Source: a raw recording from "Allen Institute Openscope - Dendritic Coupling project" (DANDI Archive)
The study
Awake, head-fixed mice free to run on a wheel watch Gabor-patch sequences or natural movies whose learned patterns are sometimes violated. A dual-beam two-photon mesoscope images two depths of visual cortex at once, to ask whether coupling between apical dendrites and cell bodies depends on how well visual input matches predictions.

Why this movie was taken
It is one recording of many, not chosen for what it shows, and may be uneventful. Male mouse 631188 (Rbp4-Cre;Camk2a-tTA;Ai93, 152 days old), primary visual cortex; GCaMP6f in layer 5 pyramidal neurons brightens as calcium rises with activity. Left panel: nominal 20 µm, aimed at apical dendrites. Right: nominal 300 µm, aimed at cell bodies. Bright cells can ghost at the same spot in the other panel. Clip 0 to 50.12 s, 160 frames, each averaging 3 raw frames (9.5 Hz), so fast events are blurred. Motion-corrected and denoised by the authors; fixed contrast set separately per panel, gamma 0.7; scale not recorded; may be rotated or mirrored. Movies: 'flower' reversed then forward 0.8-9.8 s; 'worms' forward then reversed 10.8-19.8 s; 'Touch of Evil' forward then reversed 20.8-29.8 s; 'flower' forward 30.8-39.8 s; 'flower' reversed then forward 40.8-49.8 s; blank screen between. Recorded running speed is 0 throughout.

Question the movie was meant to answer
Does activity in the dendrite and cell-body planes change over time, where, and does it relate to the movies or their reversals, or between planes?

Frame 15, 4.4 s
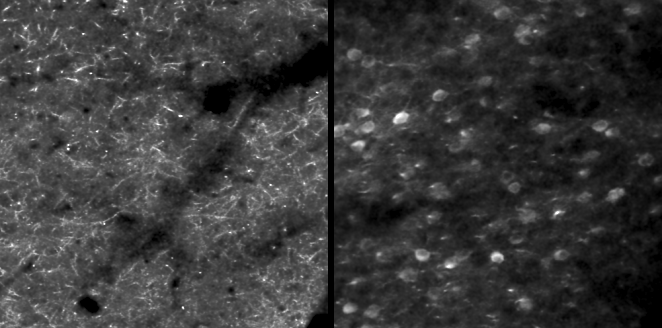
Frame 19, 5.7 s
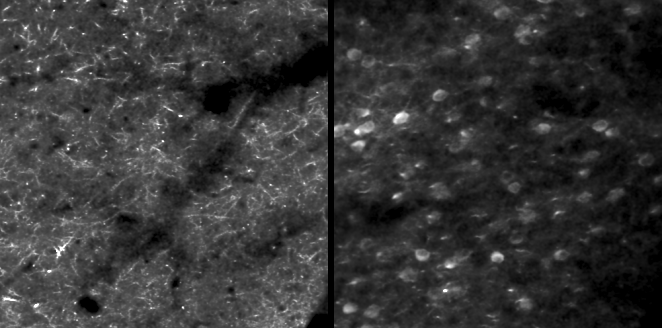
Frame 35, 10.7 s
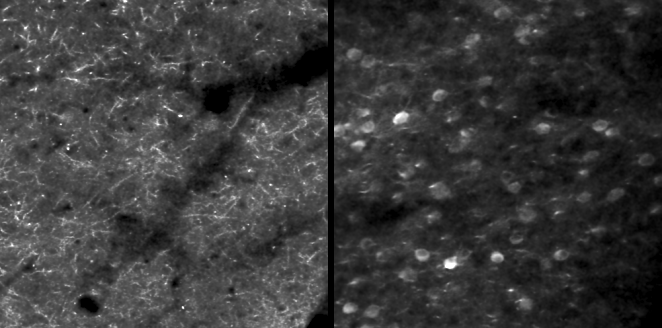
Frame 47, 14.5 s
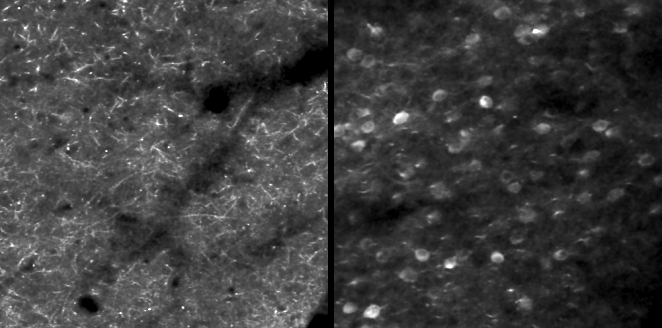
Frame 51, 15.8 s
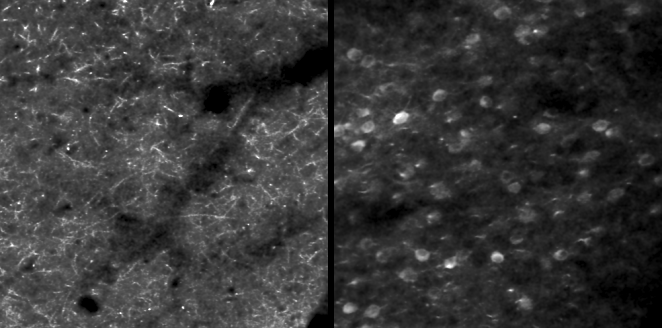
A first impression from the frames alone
One tuft branch set marks the same two moments in both showings of reversed-then-forward flower, and the two moments are not mirror images. Seen: these branches flare at 1.6 and 7.6 s, then at 41.6 and 47.9 s, which is 0.8 s and about 7 s into each showing, and they flare brightly nowhere else. Inference: if the halves are equal, a scene shown 0.8 s into the reversed half would return about 8.2 s in or later, not at 7 s. One scene recognised in both play directions therefore does not explain the pair. It needs two scenes, a preference for play direction, or context. The branches also show no bright flare during plain forward flower, including around 37.6 to 37.9 s. If the last part of both movies is the same, this suggests the response depends on what was played before. There are only two showings and one forward control, and eye position is unknown.

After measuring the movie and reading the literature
Branches flare twice, repeatably, during one altered movie
In one mouse watching movie clips, a few dendrite pieces near the brain surface lit up together twice at nearly the same moments in both showings of a part-reversed 'flower' clip, and only weakly once in the one normal showing, but two repeats cannot say whether the cause is image content, play direction or context.

What cannot be tested comes first. The clip holds two part-reversed 'flower' showings and one plain forward showing, with no frame map, reversal time or eye position. Cause and mechanism are therefore open.

What is seen is firm. Dendrite pieces beside the round vessel flare at 1.6, 7.6, 41.6 and 47.9 s: 4 of 4 large flares fall in 2 of 2 reversed-then-forward flower showings, none in the other three clips. They reach 20-27 quiet-trace SD with one spatial pattern, and the half-rise intervals are 6.11 and 6.13 s. Two more pieces, about 60 and 110 px away, join at 4 of 4 and 3 of 4 flares. A shared parent neuron is likely but inferred; no connection is visible. Image shift is negligible and the surround does not flare. Frame averaging and denoising blur time but should not create four matched flares.

The repeat is unusual within this movie. My first scan passed only one piece of the set at a strict threshold (1 of 167 sites). A rerun passed 2-4 of 412 tuft sites, depending on threshold, all in this set, 0 of 339 soma-plane sites, and none under circular shifts. Four random events would match this way with p = 9e-5, but p = 0.015 once two events per showing are granted. No parent soma was found.

The first reader missed one event. Plain forward flower is not silent: two of the four pieces brighten weakly at 35.0 s, about a quarter as strongly.

The interpretation is partly supported. If the clip reverses at its midpoint, the flares are not a mirror pair and one scene seen in both directions does not suffice. A reversal a little over 3 s into play would make them mirror images. A population symmetry scan could not settle this; its weak pooled peak, at 5.0 s, does not favour that early reversal. With equal halves, the moments of forward flower that would match the second flare are flat, which leaves room for context, but one showing with variable gain is thin evidence.

Three days earlier the same mouse saw this kind of trial without a matching pattern, but I could not identify the branches there.

The nearest known result is PMC8397750: sparse, precisely timed natural-movie episodes with varying gain in mouse V1. Several fields per cell (PMC10619982) and co-active L5 tuft branches (PMC6974354) are also known. This is one clear example of a known kind, in one branch set of one mouse.

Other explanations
1) One scene recognised in both play directions (mirror pair). The half-rises centre 3.4-3.6 s into play, so with a 0.2-0.4 s lag a reversal at about 3.1-3.4 s would make them mirror images. The record gives no reversal time and the population scan could not find one: pooled reversed-then-forward trials peak weakly at 5.0 s, which speaks somewhat against 3.1-3.4 s, but single-trial profiles disagree and non-reversing controls are similar. With equal halves this is disfavoured, as the first reader argued. About 15%.
2) Context or prediction violation. With equal halves, the second flare should match forward flower near 37.3 s or, if play restarts at the half, near 33 s; both are flat. For it: that absence. Against: one forward showing, trial-to-trial gain varies, a weak forward event exists, frame mapping unknown. About 10%.
3) Chance coincidence of spontaneous tuft events. p = 9e-5 per four-event site, 0 in all shifts, though 0.015 if 2+2 is granted. About 5%.
4) Motion, focus, averaging or denoising artefact. Shift at most 0.15 px, ring flat, remote pieces co-active. Averaging 3 raw frames and denoising blur time and could hide weak forward events, but should not make four matched flares. About 1%.
5) Crosstalk from a soma: same-position r 0.03-0.16; best soma-plane r 0.29 lies within the shift null, 0.23-0.58. About 2%.
6) Stereotyped eye movement or pupil change: untestable here, overlaps with 1-3.
These figures are judgements, not computed.

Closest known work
Nearest: PMC8397750 (opened, passages): mouse V1 L2/3 neurons answer repeated natural movies with sparse, precisely timed episodes of varying gain. Same: a few well-timed events. Differs: L2/3 neurons, identical clips, gain across weeks. Left as new: only that the pieces are in an L5 tuft plane and the clip is part-reversed. 
PMC10619982 (opened, passages): V1 cells average 10.4 movie-fields, and visual-cortex selectivity largely survives scrambled frame order. Same: several fields per clip are ordinary. Differs: electrically recorded units, scrambled rather than reversed play. 
PMC6974354 (opened, passages): L5 tuft branches in V1 co-activate (r 0.92) and almost all tuft events appear in the soma. Same: co-active pieces. Differs: identified single neurons; here no parent soma was found. 
PMC10860604 (opened by keyword): pattern-violation responses in dendrites and somata over days; different stimuli. 
PMC10849505 (not opened, abstract only): temporal expectation violations in V1 L2/3.

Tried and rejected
Mirror-symmetry scan of population activity for the reversal time: profiles disagree between trials and look like non-reversing controls. Its premise is also weak, since most sites do not repeat between the two showings. Parent soma: best r 0.29, inside the shift null. Branches in rec_15983918: the region aligns (local r 0.72), but the pieces do not co-vary above control pairs (0.65-0.80 against control median 0.78; one pair with overlapping windows excluded), and the best template match is 0.40 at 38.5 s against 0.96 in the main movie. A 4.7 s bump was dropped: its pattern differs (r -0.19 to -0.46). A looser two-window count also passes one unrelated tuft site in plain forward flower (187,261) and several sites in other mice, so that count is not specific by itself. Not runnable here: frame matching, eye-position regression, all session repeats.

